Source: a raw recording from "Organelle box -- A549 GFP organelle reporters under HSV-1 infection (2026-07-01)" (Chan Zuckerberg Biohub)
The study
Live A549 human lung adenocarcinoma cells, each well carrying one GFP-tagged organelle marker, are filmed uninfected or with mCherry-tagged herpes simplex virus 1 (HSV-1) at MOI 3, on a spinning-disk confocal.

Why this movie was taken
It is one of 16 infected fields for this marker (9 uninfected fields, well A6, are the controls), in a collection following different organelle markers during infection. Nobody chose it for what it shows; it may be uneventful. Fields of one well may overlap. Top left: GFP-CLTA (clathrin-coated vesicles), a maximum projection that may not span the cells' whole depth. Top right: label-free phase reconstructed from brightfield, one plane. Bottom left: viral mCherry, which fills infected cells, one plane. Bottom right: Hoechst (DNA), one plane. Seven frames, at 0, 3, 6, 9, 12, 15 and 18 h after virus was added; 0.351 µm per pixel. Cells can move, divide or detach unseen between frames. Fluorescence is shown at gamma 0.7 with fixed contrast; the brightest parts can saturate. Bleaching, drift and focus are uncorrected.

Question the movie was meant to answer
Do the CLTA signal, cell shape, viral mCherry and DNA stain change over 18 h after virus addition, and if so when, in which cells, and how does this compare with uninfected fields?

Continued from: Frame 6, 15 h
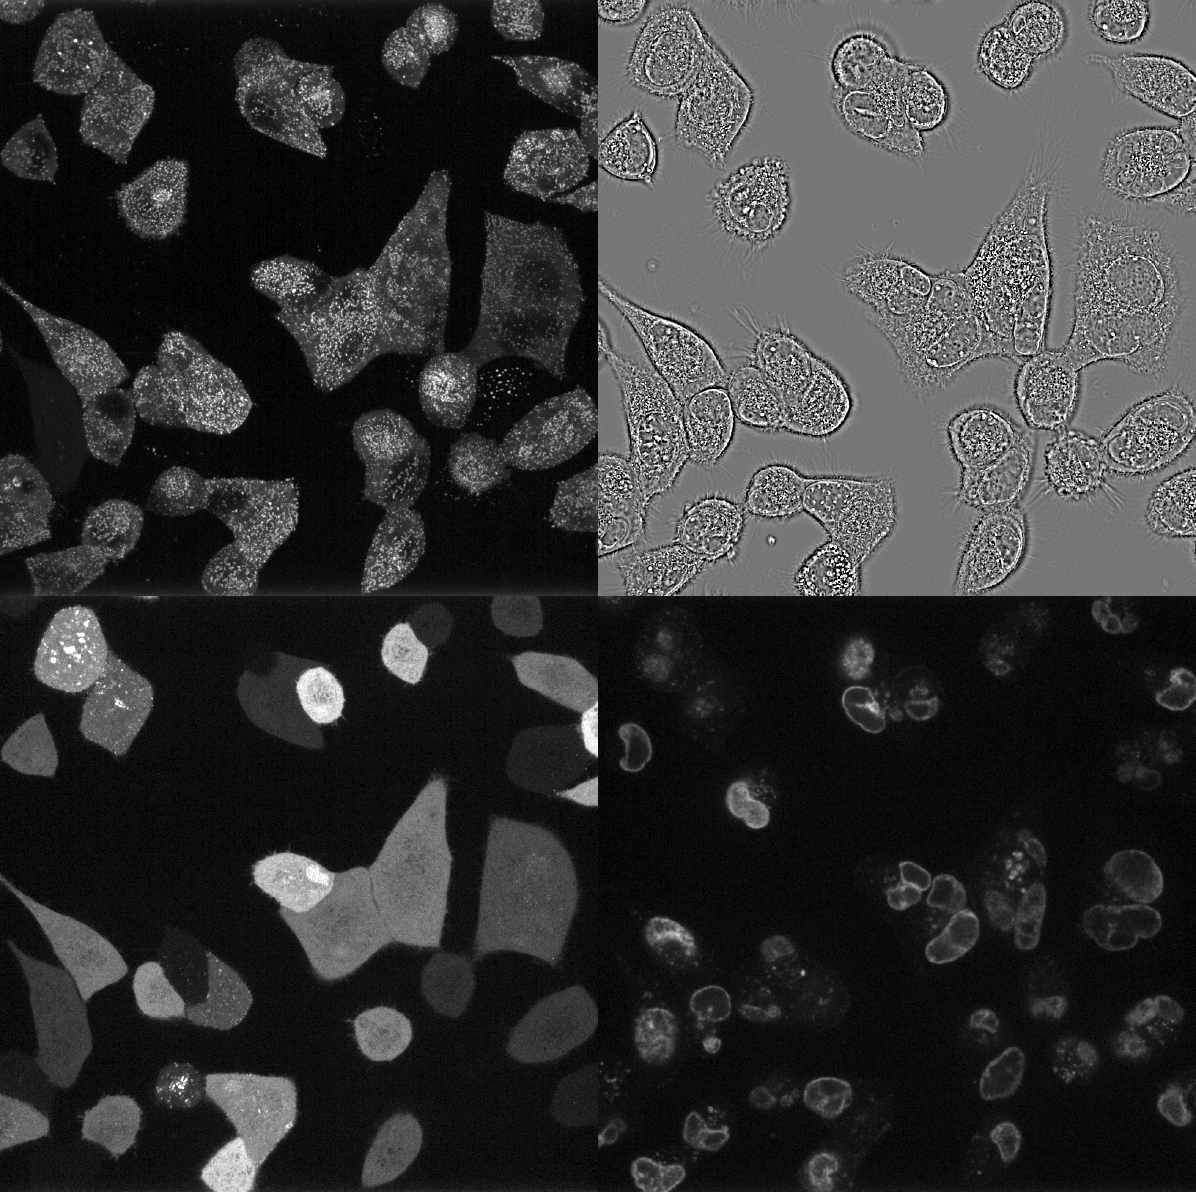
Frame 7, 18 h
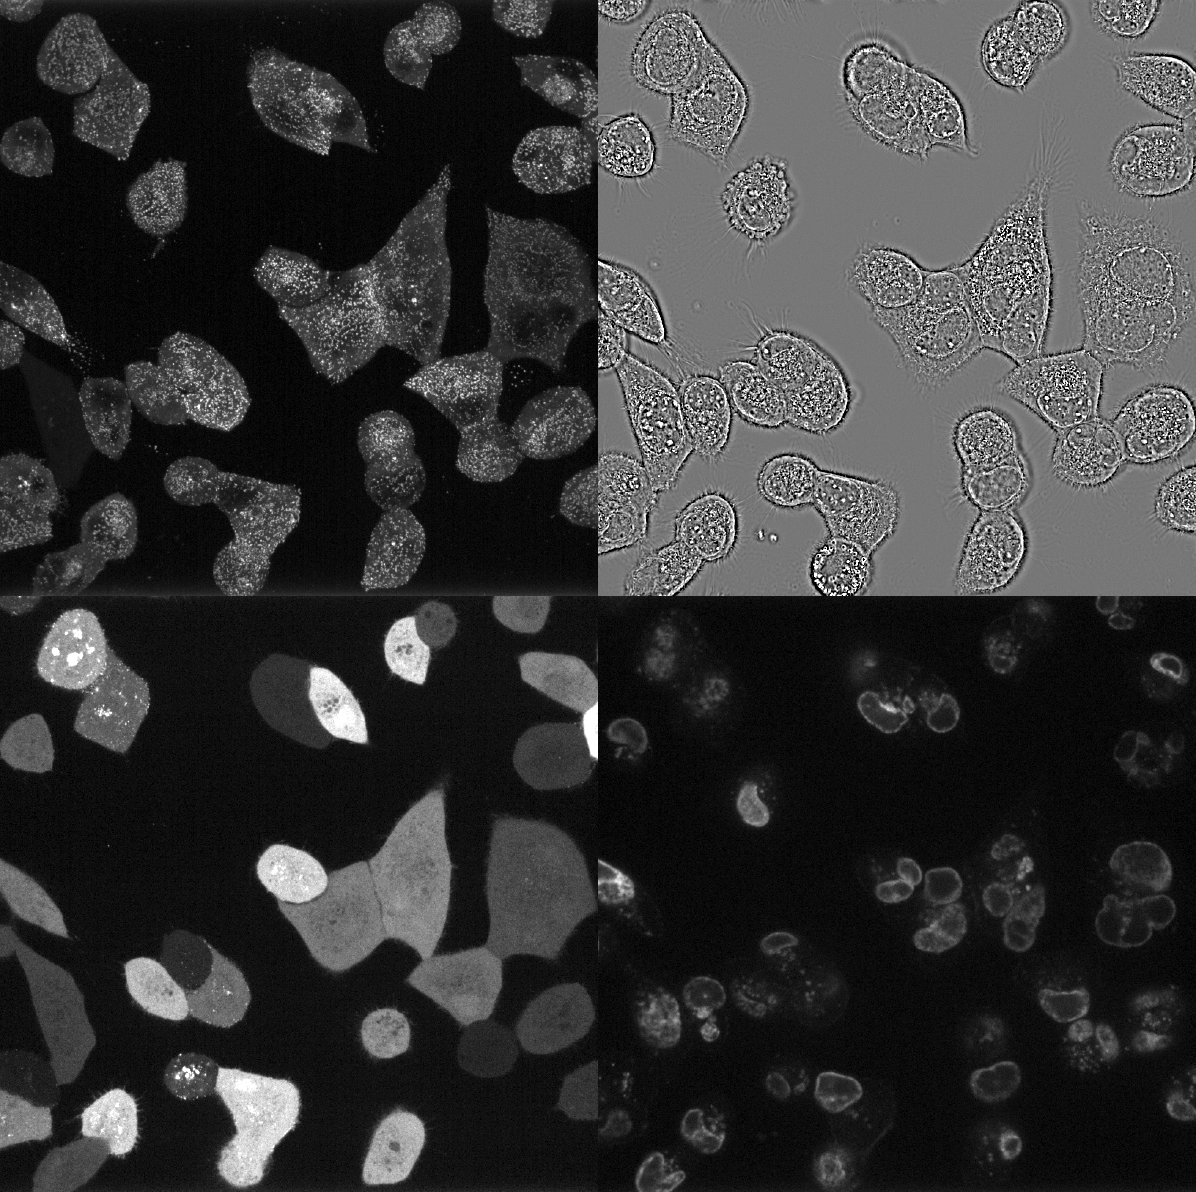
Infected cells are still making viral protein without visible loss from the field over this interval, and some remain motile. Every visible cell except the left-hand one now contains mCherry. The cell below the central island, rounded with faint mCherry at 15 h, has spread again while its mCherry rises strongly; its nucleus now shows a Hoechst-bright rim. Its rounding was therefore reversible, and reporter expression doesn't prevent adhesion.

The step in mCherry between the two bottom neighbours has vanished as both converge on a similar level, although phase still outlines a rounded lower cell. Round mCherry-excluding voids are clearer in several bright cells, probably vacuoles, lipid droplets or swollen organelles. In the rounded upper-left cell, the mCherry bodies are fewer and larger, suggesting coalescence. The nuclear patch in the island-edge cell has gone or left the plane, but the upper bottom neighbour now has mCherry concentrated inside its rimmed nucleus.

GFP-CLTA puncta persist, so coats are not lost wholesale, but strong juxtanuclear clusters are down to about three, against 18 to 29 in uninfected fields. The left spindle has withdrawn, leaving puncta behind it. The mCherry-negative left-hand cell has again lost its compact cluster, so that pool can fluctuate without detectable reporter.

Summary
HSV-1 expresses its genes and replicates its DNA in the nucleus, then borrows Golgi/endosomal membranes for envelopment, while clathrin coats sort cargo there and at the plasma membrane. At 0 h these A549 cells were spread in islands, with GFP-CLTA in scattered puncta and many juxtanuclear clusters. By 6 h many cells had contracted and the islands were breaking up, with mCherry just detectable in two rounded cells and perhaps a flat one. About 17 cells expressed it at 9 h, and all visible cells but one by 18 h, at widely differing levels. From 9 h, Hoechst shifted to nuclear rims in some expressing cells, and in more by 15–18 h, probably because replication compartments displaced chromatin; mCherry gathered inside some cleared nuclei from 12 h. Some cells flattened again: one below the central island rounded by 15 h and had respread by 18 h. GFP-CLTA puncta persisted, but strong juxtanuclear clusters became rare. One left-hand cell stayed mCherry-negative, so it was either uninfected or not expressing the reporter.

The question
All four readouts change, and three uninfected fields do not follow. Viral mCherry is doubtful at 6 h, unmistakable at 9 h, near-universal at 18 h; uninfected fields stay at background. Cell cover falls from 75% to 41%, starting by 6 h and mostly before detectable mCherry, whereas uninfected fields spread from 60–70% to 90–98%, still dividing. Strong GFP-CLTA clusters fall from 22 to 3 per field (two other infected fields: about 21 to 3–4), while uninfected fields keep 15–29; rounding may contribute, but HSV-1 disperses the Golgi in other cells (PMC5572415). Hoechst rims rise to about half of measurable nuclei, against none in uninfected fields at 18 h. Median Hoechst drops about 63%, against roughly a third uninfected, so bleaching or dye dilution explains only part. The negative cell also contracts, so reporter level doesn't predict shape. Each condition is one well. Compare 0, 6, 9 and 18 h.

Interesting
First, in the rounded upper-left cell mCherry specks at 12 h gave way to large bodies by 15–18 h; its neighbour had specks from 9 h but kept mainly small ones. They could be protein aggregates, lysosomal material or viral assemblies. Growth is fairly certain; coalescence is likely but unproven. Frequent imaging with lysosomal dye and capsid staining, then electron microscopy, would discriminate.

Second, the two bottom neighbours differ sharply in mCherry at 15 h but look almost uniform at 18 h. Little of the area saturates, so clipping isn't the reason, and another adjoining expressing pair keeps a dark seam. Cell fusion could mix their cytoplasm, but matching expression or overlap could too, and phase still shows a rounded outline. My confidence is low. Stacks, a membrane marker and photobleaching one partner would test continuity.

Third, retracting cells leave GFP-CLTA puncta on the substrate; one patch lasts from 6 h to about 15 h. These may be adhesive clathrin structures or membrane remnants such as migrasomes. Elsewhere clathrin leaves such adhesions outside the rounded cell body during mitosis (PMC10920918), which weakens the first reading. The residue is clear, its identity isn't. Integrin αvβ5, tetraspanin and membrane staining in both conditions would separate these.

